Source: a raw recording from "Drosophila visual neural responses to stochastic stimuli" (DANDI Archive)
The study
The authors manipulate single cell types in the fly's motion-detection circuit, mostly through ion channel expression, and ask how the timing of excitatory and inhibitory inputs relates to speed tuning. T4 (light edges) and T5 (dark edges) are direction-selective; T4 is excited by Mi1 and Tm3 and inhibited by Mi4 and the amacrine cell CT1.

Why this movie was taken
It is one of many recordings across genotypes, not chosen for what it shows, and may be uneventful. A living female fly is imaged by two-photon microscopy (930 nm) in the optic lobe. T4 and T5 express GCaMP6f, brighter when calcium rises; tetanus toxin blocks synaptic output of CT1. Left panel: fluorescence at fixed contrast. Right panel: dF/F against each pixel's 25th percentile in the clip, -34.7% (black) to +248.7% (white). The clip covers 0 to 59.69 s, 195 frames, each averaging 4 raw frames (stated 13 Hz; a series header says 3 Hz, taken as an error), with 1 px smoothing. It is the first 780 of 12762 raw frames. Visual stimuli were used, but their content and timing here are not stored. Stripes or uniform flicker are probably stray stimulus light; black margins and jumps may come from motion correction. No scale; orientation may be rotated or mirrored.

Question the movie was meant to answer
How do T4 and T5 respond to visual stimuli when CT1 output is blocked?

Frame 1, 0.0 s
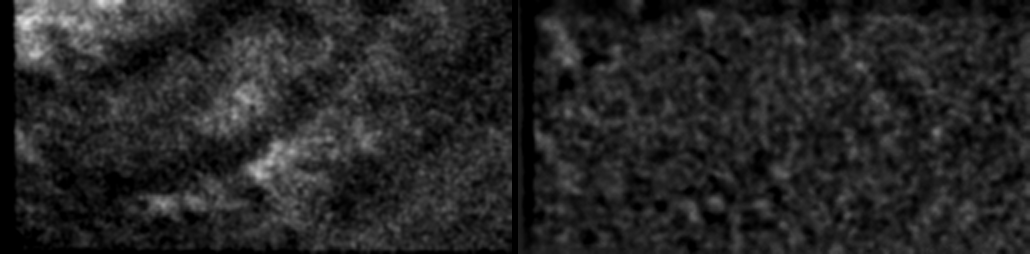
T4 and T5 are the fly's first direction-selective neurons: each compares light signals from neighbouring points in the eye, T4 for brightening edges and T5 for darkening ones. From other work, their dendrites lie in medulla layer 10 (T4) and lobula layer 1 (T5), and their axons sort by preferred direction into four lobula plate layers. Selectivity arises when excitation and inhibition reach the dendrite from offset points with different timing. CT1, a single wide-reaching GABAergic cell per optic lobe with nearly independent terminals in each column, supplies part of that inhibition to both cell types. Here tetanus toxin, which cleaves synaptobrevin, should stop CT1's vesicle release. T4 would keep GABAergic Mi4 and C3 at the base of its dendrite, whereas T5 would lose its only inhibitory columnar input (connectome, PMC6338461). The experiment asks how responses change without CT1; weaker suppression of non-preferred motion or altered speed tuning are plausible outcomes.

At this moment the population is close to its calcium baseline. GCaMP6f marks oblique bands of neuropil separated by dimmer gaps, probably layered T4/T5 processes, though the frame cannot assign them to lobula plate, medulla or lobula. Brighter bands may simply hold more indicator or processes, because dF/F is low and grainy nearly everywhere. The slightly raised patches near the brightest neuropil are too weak to call a response.

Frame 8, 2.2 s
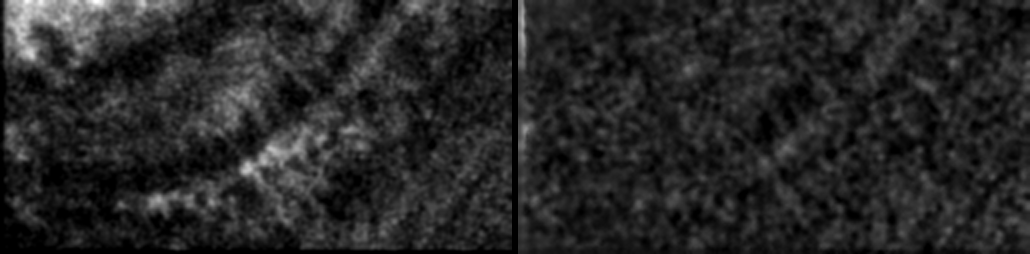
T4 and T5 stay near their calcium baseline through these two seconds, with no sustained or spreading GCaMP6f rise. One oblique strip of neuropil and its continuation become crisper and slightly brighter at 0.3, 1.2 and 2.2 s, then soften in between. dF/F along the strip rises only faintly, while the patches near the brightest neuropil, noted earlier, fade when the strip sharpens and return when it blurs. This switching between two views fits the living brain shifting slightly through the focal plane, probably from muscle or breathing movements, better than repeated calcium transients, though a small response inside the strip cannot be excluded.

The quiet suggests that blocking CT1 output does not set off large spontaneous bursts here, at least in this window. It cannot show whether resting calcium is higher than normal, because dF/F is scaled to this fly's own baseline. Lost inhibition may matter mainly when motion drives excitation onto the dendrites.

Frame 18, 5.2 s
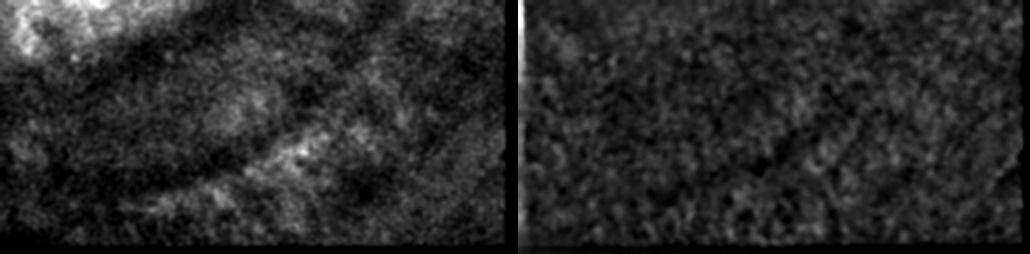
T4 and T5 remain near their calcium baseline, and the fly's brain movement accounts for most of what changes. The oblique strip sharpens again at 3.1 and 4.3 s and softens between, with only a faint dF/F line along it, so the tissue is probably still moving in and out of the focal plane. By 5.2 s the displacement is larger: the strip's upper continuation blurs, and dF/F shows a dark line along its edge with weakly raised grain beside it. A new dark margin at the same moment indicates a motion-correction shift, so this paired rise and fall is better explained by misaligned neuropil than by inhibition or a calcium response.

In other work, effective motion drives clear GCaMP6f signals in these cells. The continued quiet may therefore mean that little effective motion is reaching their receptive fields, but without stimulus timing it says nothing about tuning without CT1.

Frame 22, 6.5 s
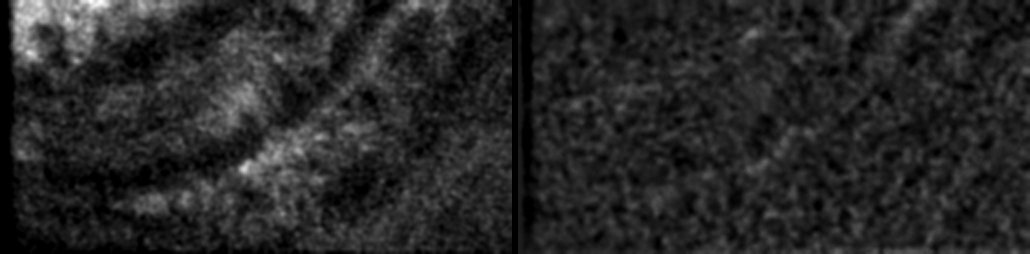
T4 and T5 remain near their calcium baseline, and the brain's displacement partly reverses. The margin left by motion correction moves to the opposite side by 6.5 s, and the paired dark and raised edges along the strip at 5.2 s do not persist, which supports reading them as misalignment. The strip is crisp at 5.5 s and softer at 6.2 s, when dF/F is nearly featureless. At 6.5 s its upper continuation sharpens again, with only a faint dF/F line along both parts. Because this rise follows the sharpened anatomy and appears in a single frame, refocusing explains it better than calcium entry, though a weak response cannot be excluded.

Low resting activity without CT1 output is plausible: in other work, T4 and T5 calcium signals are strongly thresholded, so modest loss of inhibition need not show until excitation arrives. Remaining inhibition, such as Mi4 onto T4, probably helps too, but this quiet interval cannot separate the two.

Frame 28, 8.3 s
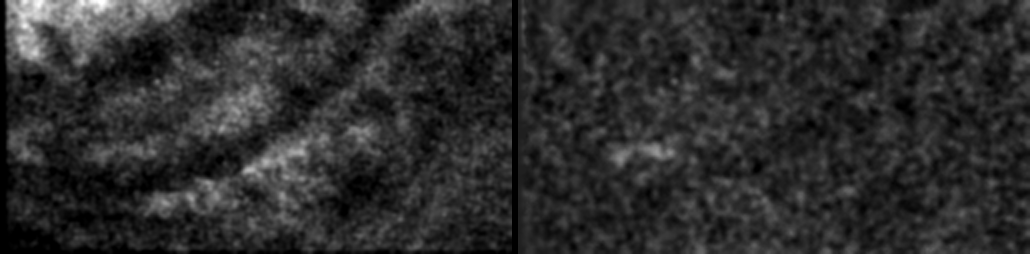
A small group of T4 or T5 processes begins a calcium rise at the end of this interval, the first clear response candidate so far. The population stays near baseline from 6.8 to 8.0 s. At 8.3 s, GCaMP6f brightens in a short stretch on the lower edge of the band above the oblique strip, where dF/F averages about 43% above the rest of the field, roughly eleven times that site's usual scatter. Unlike the earlier refocusing, this rise does not follow the strip: the strip is crisp at 8.0 s without a matching dF/F signal and softer at 8.3 s. No clear dark edge is paired with it, and the tissue is barely displaced, so movement explains it poorly.

In the same frame the whole field begins to brighten slightly, by a similar absolute amount in dim gaps and labelled bands. Calcium should scale with GCaMP6f, so this even glow is probably stray light from a brightening visual display. The cells are therefore probably being driven visually. The signal's narrow extent along the band fits excitation reaching neighbouring columns, perhaps within one direction layer, rather than widespread disinhibition after CT1 block.

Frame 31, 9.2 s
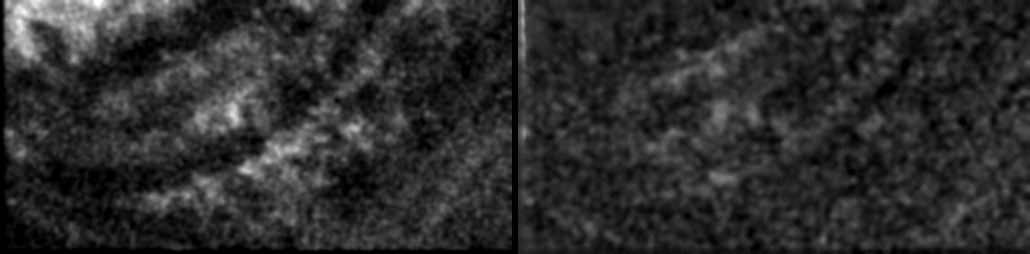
T4 and T5 processes carry a real but modest calcium rise here, since the signal at 8.3 s persists and spreads instead of vanishing in one frame. At 8.6 s, dF/F is raised farther along the same band, in its bright middle and on its upper edge. By 8.9 s about a tenth of the imaged field is active; the middle is strongest, near 50% above the field, while the first site fades. Weaker patches appear near the far end of the oblique strip and in neuropil beyond it. At 9.2 s the middle weakens and the upper edge peaks as a thin line. The strip also sharpens then, but that edge has been rising since 8.6 s, so calcium entry explains it better than refocusing alone.

Because neighbouring columns view neighbouring points in space, the shift from lower edge to middle to upper edge could reflect a moving edge exciting T4/T5 in sequence. Most sites start within about 0.3 s of each other, however, so separate inputs with different peak times fit as well. The field-wide glow that began with the rise continues, supporting a visual trigger.

The activity stays patchy, with no sign of runaway excitation without CT1 output, but direction preference cannot be judged.

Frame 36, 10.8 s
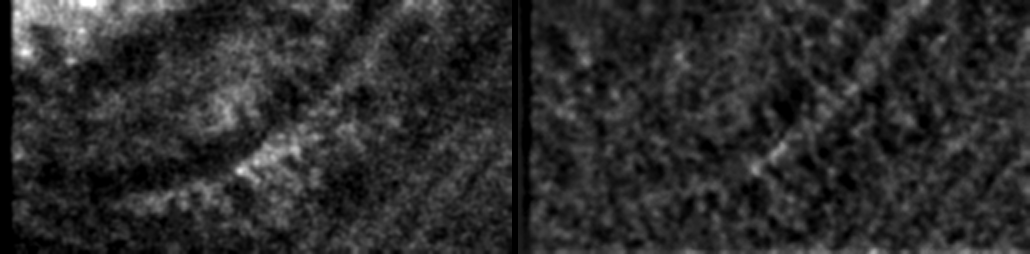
The T4/T5 calcium rise subsides over this interval, so the activity that began at 8.3 s looks like a brief, local transient lasting about two seconds. By 9.5 s the dF/F patches in the band's middle and beside the oblique strip weaken. A small focus farther along the band, next to the gap above the strip, becomes clearest at 9.8 s and lingers at 10.2 s. A weak patch at the band's opposite end rises at about the same time, and neuropil beyond the strip stays slightly raised to about 10.5 s. Late activity at both ends argues against a single one-way sweep across columns, although separate inputs or slow drift remain possible.

The local signal ends while the field-wide glow, probably display light, stays up. The cells therefore seem to have answered a change rather than the light level itself. Mi1 and Tm3, which excite T4, give responses that decay during a sustained step (review, PMC7069908), so their drive may simply have faded; calcium is then cleared and GCaMP6f releases it. Activity evidently can end without CT1 output, but whether it ends more slowly than normal needs a control.

At 10.8 s, dF/F rises along the strip beside a dark edge, as motion correction leaves a wider margin. Misaligned neuropil explains this better than a new response.

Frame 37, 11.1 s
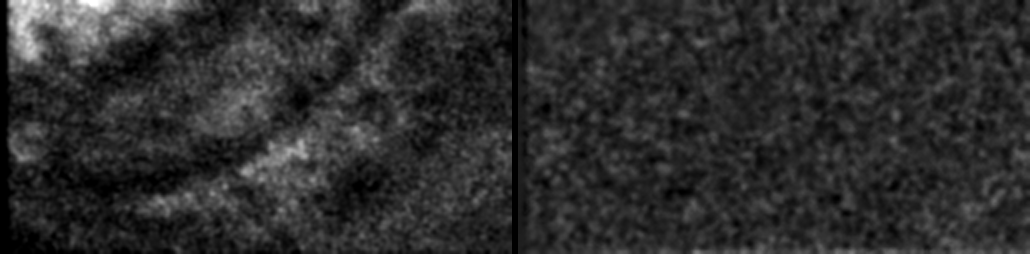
T4 and T5 show almost no local calcium signal beyond the even glow, with little trace left of the 8.3 to 10.5 s transient in the band that carried it. The dF/F line along the oblique strip and the dark edge beside it disappear together within one 0.3 s frame, as the strip's upper continuation softens and the motion-correction margin narrows. GCaMP6f could lose much of a small signal in that time, but calcium clearance would not also erase the neighbouring dark edge, so this strengthens the reading of misaligned neuropil at 10.8 s.

The field as a whole has not returned to its starting level: dF/F averages about 11%, against about 4% before 8.3 s. This excess is spread evenly over labelled bands and dim gaps, so it is probably display light rather than lingering calcium. The local quiet under continuing light suggests that T4 and T5 need a further change or motion to respond. Mi4's sustained response to light (PMC7069908) could also hold T4 down without CT1, though T5 lacks that input. Whether the missing inhibition changes motion responses cannot be judged.

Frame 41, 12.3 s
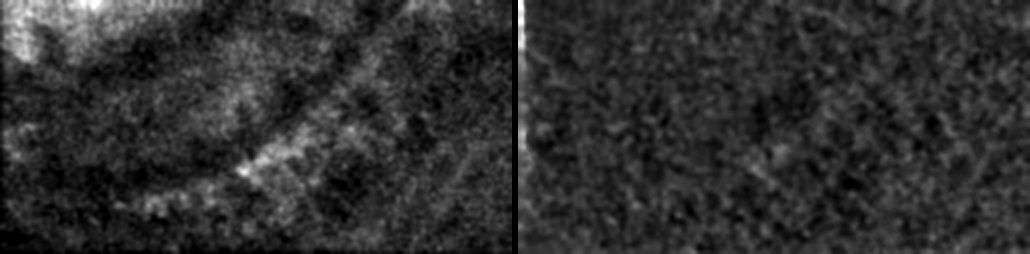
T4 and T5 show no new local calcium rise for another second: dF/F is even grain from 11.4 to 12.0 s, and the band that carried the 8.3 to 10.5 s transient does not light up again. Its overall level stays raised, however, because the field-wide glow, probably display light, persists at about the level of 10.5 s. At 12.3 s a small patch at the near end of the oblique strip rises faintly, with a darker area in the neighbouring gap, just as the strip sharpens. The tissue is displaced sideways in that frame, so shifting neuropil explains the pair better than calcium entry. The strong dF/F rise along the image margin is tissue moving into pixels that motion correction often leaves empty, not activity.

Steady light therefore does not keep these processes active within about two seconds of their transient, even without CT1's output. T4 and T5 probably still depend on fresh columnar excitation to cross their calcium threshold.

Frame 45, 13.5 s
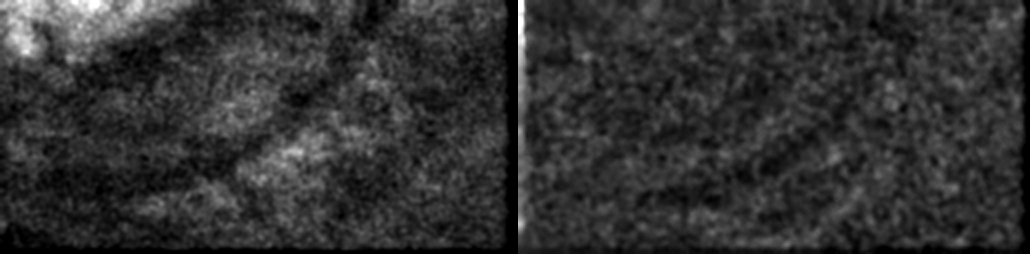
T4 and T5 still show no local calcium response, although the display probably brightens further. Between 12.6 and 13.5 s the field-wide glow roughly doubles from its level at 10.5 s, again by a similar amount in dim gaps and labelled bands, as light would do and calcium in GCaMP6f-filled processes would not. The band active at 8.3 to 10.5 s does not follow it. The faint patch on the oblique strip at 12.3 s is gone by 12.6 s, supporting its reading as shifting tissue. At 13.5 s the strip blurs, a dark dF/F line follows its upper edge with weakly raised grain beyond, and a motion-correction margin appears. This repeats the 5.2 s pattern, so displaced neuropil explains it better than inhibition.

A slower or spatially uniform brightening may excite these motion detectors poorly, or may fall outside the imaged cells' receptive fields. Mi4 and Mi9 probably also help hold T4 below threshold without CT1 output, while TmY15 contacts both T4 and T5 and is putatively inhibitory (PMC6338461). The quiet cannot separate these possibilities.

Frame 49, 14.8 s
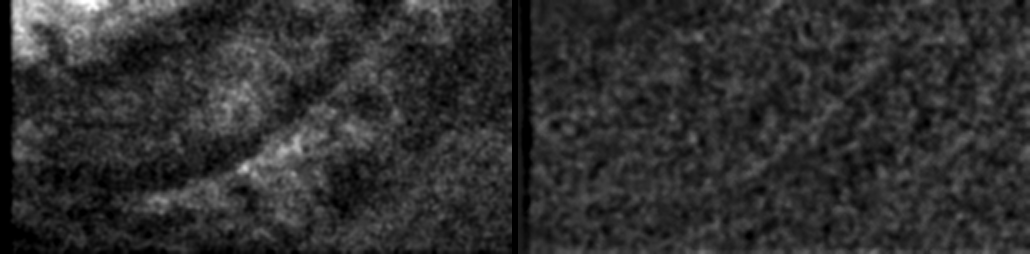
T4 and T5 stay without a local calcium response, now more than four seconds after their brief transient, although the field-wide glow remains high and steady. The dark dF/F line along the oblique strip at 13.5 s is gone one frame later, just as the strip sharpens, which supports displaced neuropil rather than inhibition. At 13.8 s a short raised streak appears on the strip's far upper continuation, but it is lost by 14.2 s. A weak local calcium signal is possible, although tissue coming back into focus explains it at least as well. dF/F is then even until 14.8 s, when a thin, faint line follows the sharpened upper continuation as the motion-correction margin switches sides, again fitting movement.

Tetanus toxin stops CT1's vesicle release but leaves the cells' columnar excitatory inputs in place. The quiet under probable steady light suggests that those inputs have adapted or see no effective motion here, and that losing CT1 output alone does not keep T4 and T5 visibly active.

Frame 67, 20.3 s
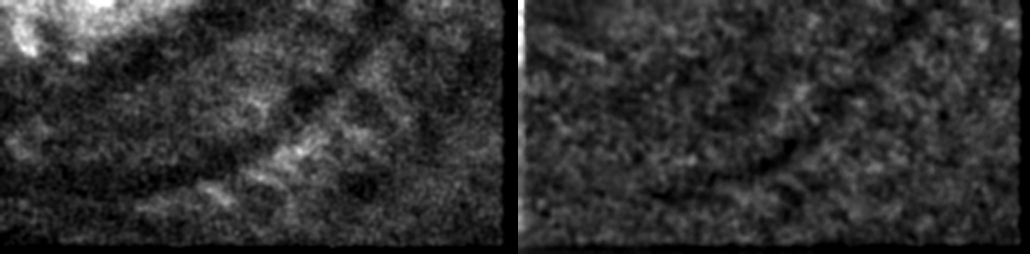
T4 and T5 show no second local transient from 14.8 to 20.3 s, while the even glow over the whole field stays up. dF/F is mostly uniform apart from coarser grain at 18.5 s, when the tissue is displaced sideways for a single frame. At least some of the cells in this band can evidently be excited, because they responded at 8.3 to 10.5 s, so the silence points to a lack of effective change in their receptive fields.

At 20.3 s the brain is displaced more strongly. The oblique strip breaks into short segments, dF/F darkens along its upper edge, and a raised streak appears beside the brightest neuropil. These paired changes fit tissue sliding sideways and probably in depth, cutting through different T4/T5 processes, better than inhibition. A weakly raised patch on the lower edge of the band above the strip could hide a small calcium response, but it adjoins the dark line, so persistence after realignment is needed.

The long quiet under steady light again suggests that losing CT1 output does not by itself drive sustained calcium activity, though it leaves responses to motion unresolved.

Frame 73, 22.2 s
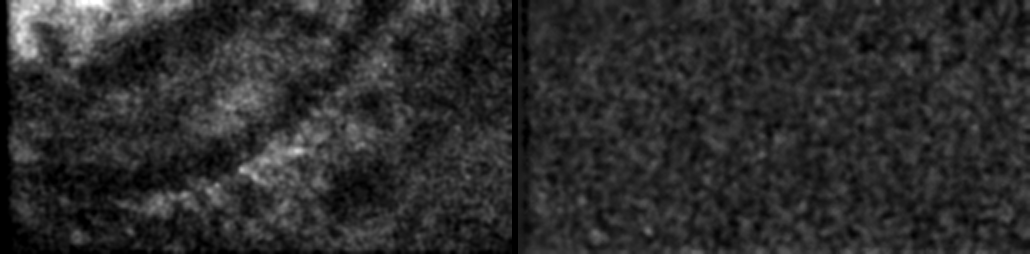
T4 and T5 show no local calcium response as the field-wide glow starts to fade. From about 21.5 s the even offset that has covered the field since 8.3 s begins to fall, and by 22.2 s it is down by roughly two fifths, in dim gaps and bright bands alike. If this is the display dimming, OFF-sensitive T5 cells might be expected to respond, yet no patch of dF/F appears. The dimming may be too gradual, lack motion these cells prefer, or miss their receptive fields.

The brain also returns to near its earlier position. By 20.6 s the broken segments of the oblique strip have rejoined, and the dark dF/F edge and the weak patch on the band above it have both gone. The patch fails the persistence test, and its shared end with the dark edge favours displaced neuropil. The streak beside the brightest neuropil leaves only a faint remnant at 20.6 s. The strip sharpens at 21.2 s without a matching dF/F rise.

If the toxin acted through development, the circuit may have compensated for lost CT1 inhibition, but this recording cannot test that.

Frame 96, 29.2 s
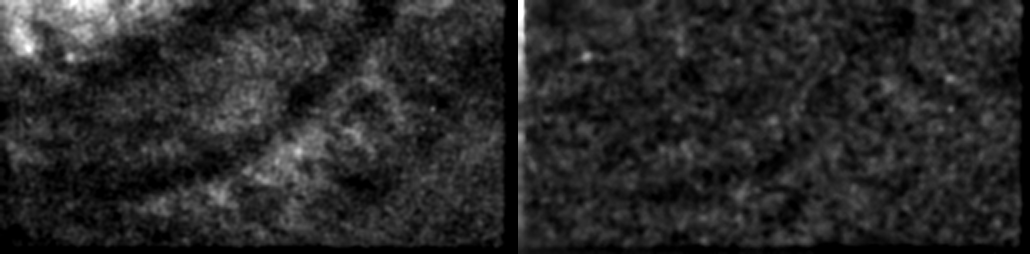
T4 and T5 stay locally quiet while the field-wide glow fades away. The even offset falls steadily to its starting level by about 26 s, probably because the display darkens, and the last three seconds are at baseline. No patch of dF/F accompanies the fading, so these processes give no visible response to darkening, unlike the brightening at 8.3 s. This could mean that the active band is dominated by T4, or that the darkening was too slow or badly placed for T5 here. A pinpoint rise at 28.0 s sits on the oblique strip in a frame where the tissue is displaced sideways, so it is probably shifted neuropil.

By 29.2 s the brain has shifted again: the strip blurs, dF/F darkens along its upper edge, and motion-correction margins widen. A small raised spot at the edge of the brightest neuropil has a matching bright point in raw fluorescence, but the displacement makes a newly exposed process as likely as calcium entry.

In other flies, octopamine raises the responses of wide-field motion neurons (PMC3411070, PMC3810598). If this fly is moving, that alone evokes no broad rise without CT1 output, probably because gain still needs visual excitation to act on.

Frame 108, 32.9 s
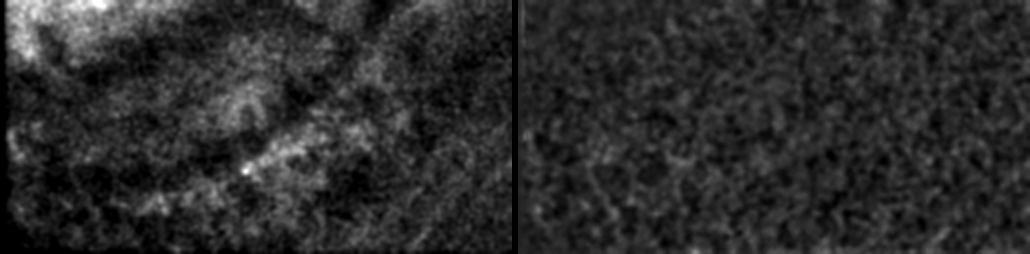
T4 and T5 stay at their calcium baseline until the end of this interval, when a weak local rise may begin. The raised spot beside the brightest neuropil and the dark edge along the oblique strip are both gone by 29.8 s as the strip sharpens. Their shared end favours a briefly exposed process over calcium entry at that spot. At 31.1 s the strip and its upper continuation sharpen with only a faint dF/F line along them, and dF/F is even again by 31.7 s, so this is probably refocusing too.

At 32.9 s a dim part of the band above the strip rises by about 20% over the rest of the field, five to six times its usual scatter. The field-wide glow starts to return in the same frame, as it did at 8.3 s, so a second visual drive is likely. Thin rims around rounded dark spaces appear beside this patch and in the neighbouring gap. The motion-correction margin changes sides, but the tissue is well aligned. The rims could be T4/T5 cell bodies, whose cytosolic GCaMP6f largely spares the nucleus, or fine processes skirting unlabelled structures, revealed by rising calcium or a small change in depth. The bright point on the strip has no clear dF/F counterpart.

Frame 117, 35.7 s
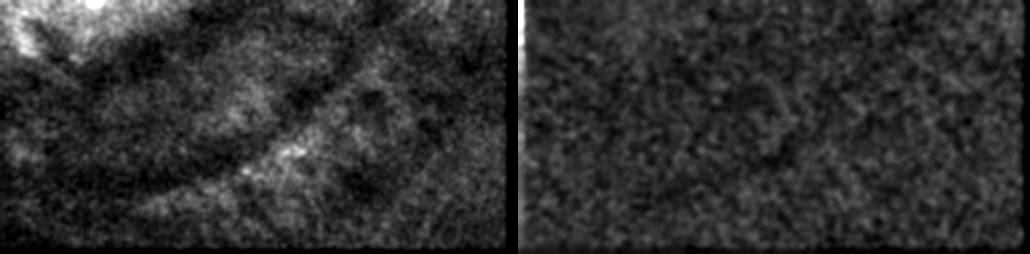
A group of T4 or T5 processes carries a second brief calcium rise, in the same band as the transient at 8.3 to 10.5 s. At 33.2 s, dF/F rises in patches in the band's bright middle and along its lower edge toward the near end of the oblique strip, joining the dim patch that appeared at 32.9 s, and raw fluorescence in the middle brightens too. These sites stay raised at 33.8 s. By 34.5 s a lower-edge focus is strongest, about 40% above the field with matching bright points in GCaMP6f, while the middle fades. It weakens at 34.8 s and is gone by about 35.4 s. The signal outlasts a change in motion-correction margin and does not follow the sharpening strip, so calcium entry explains it better than movement.

The field-wide glow climbs over the same second, 24.6 s after its first onset, and stays up after the local signal ends. Recurrence of both together makes renewed visual excitation much more likely than spontaneous input. The sites do not repeat the first rise's order from lower edge to middle, so this event gives no support for a consistent sweep across columns. The rims at 32.9 s vanish by 33.2 s. The faint arc beside a dark patch at 35.7 s accompanies another shift.

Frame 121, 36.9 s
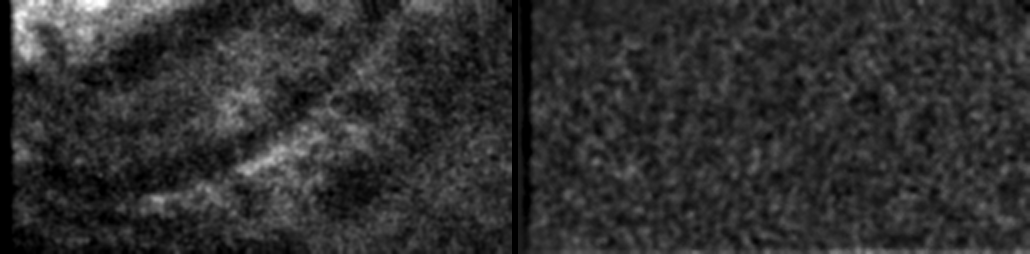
T4 and T5 show no local calcium signal about two seconds after the second brief rise, and the band that carried it does not light up again. dF/F is even grain from 36.0 to 36.9 s, but its level stays raised across the whole field because the even glow, probably display light, persists. The faint arc and dark patch at 35.7 s vanish together by 36.0 s, which supports reading them as displaced neuropil. The oblique strip is crisp at 36.3 s with no dF/F rise along it, and the motion-correction margin then changes sides without a matching signal, so this movement is small enough not to mimic activity.

Like the first transient, the second ends while the light stays on and leaves no visible local afterglow or rebound. The cells' excitation has probably adapted, and calcium pumps and remaining inhibition may be enough to restore rest without CT1 output. The toxin block itself is not visible here: GCaMP6f reports T4/T5 calcium, not CT1 release, so residual CT1 inhibition cannot be ruled out from this recording.

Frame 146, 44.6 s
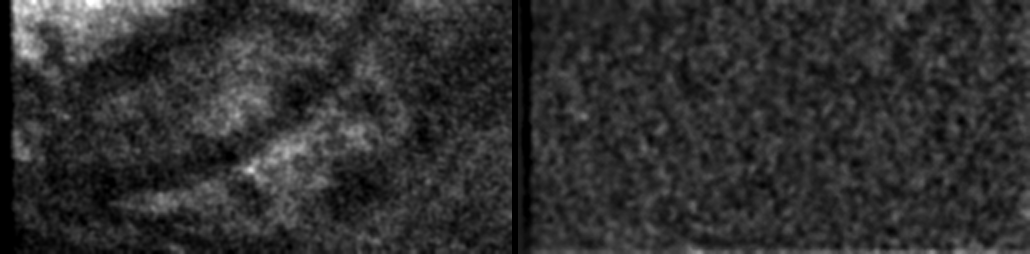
T4 and T5 show no local calcium rise for these nearly eight seconds, and the band that carried both brief rises stays quiet. The field-wide glow holds steady throughout, at about the level of the first bright period, so the cells are probably facing continued display light without responding. dF/F is otherwise even grain, with only a dot-sized rise near the band's bright middle at 39.4 s that is gone by 40.6 s and no stronger than the surrounding noise. The oblique strip is crispest at 38.2 s, with a bright point but no matching dF/F rise, which again fits small focal movement.

A plateau with the same size in dim gaps and labelled bands is not a build-up of calcium, although mild bleaching could hide a small drift. If losing CT1 output steadily disinhibited these cells under light, its effect should reach many columns, because CT1 has terminals in each. The sparse, local activity at light onset instead suggests that changing columnar excitation sets when these cells cross threshold.

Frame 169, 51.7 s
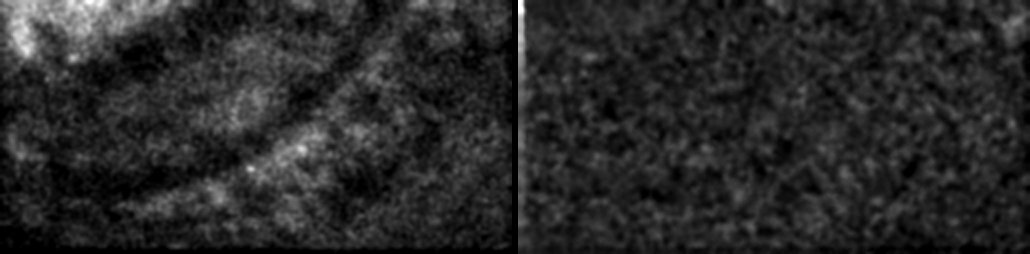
T4 and T5 stay locally quiet for another seven seconds, about 17 s since the second brief rise, while the field-wide glow fades again. The even offset falls from about 45.5 s to its starting level near 50 s. As in the first fading, no dF/F patch appears in the band that carried both rises, so darkening again fails to excite these processes visibly. Thin dF/F lines along the oblique strip and its upper continuation at 47.7 and 51.1 s each last one frame and coincide with a sideways displacement of the tissue, so they are misaligned neuropil rather than calcium entry. By 51.7 s the strip's bright points are redistributed and the brightest neuropil looks smaller, while the motion-correction margin shifts. A weak dF/F patch in the far corner appears only then, so new tissue entering the plane explains it better than calcium entry.

The two earlier rises began 24.6 s apart, each with the onset of the glow. If a repeating stimulus drives them, a third might come near 57 s, though two events cannot establish a period. Meanwhile, the long silence suggests that any tonic excitation remaining without CT1 output stays below the cells' calcium threshold.

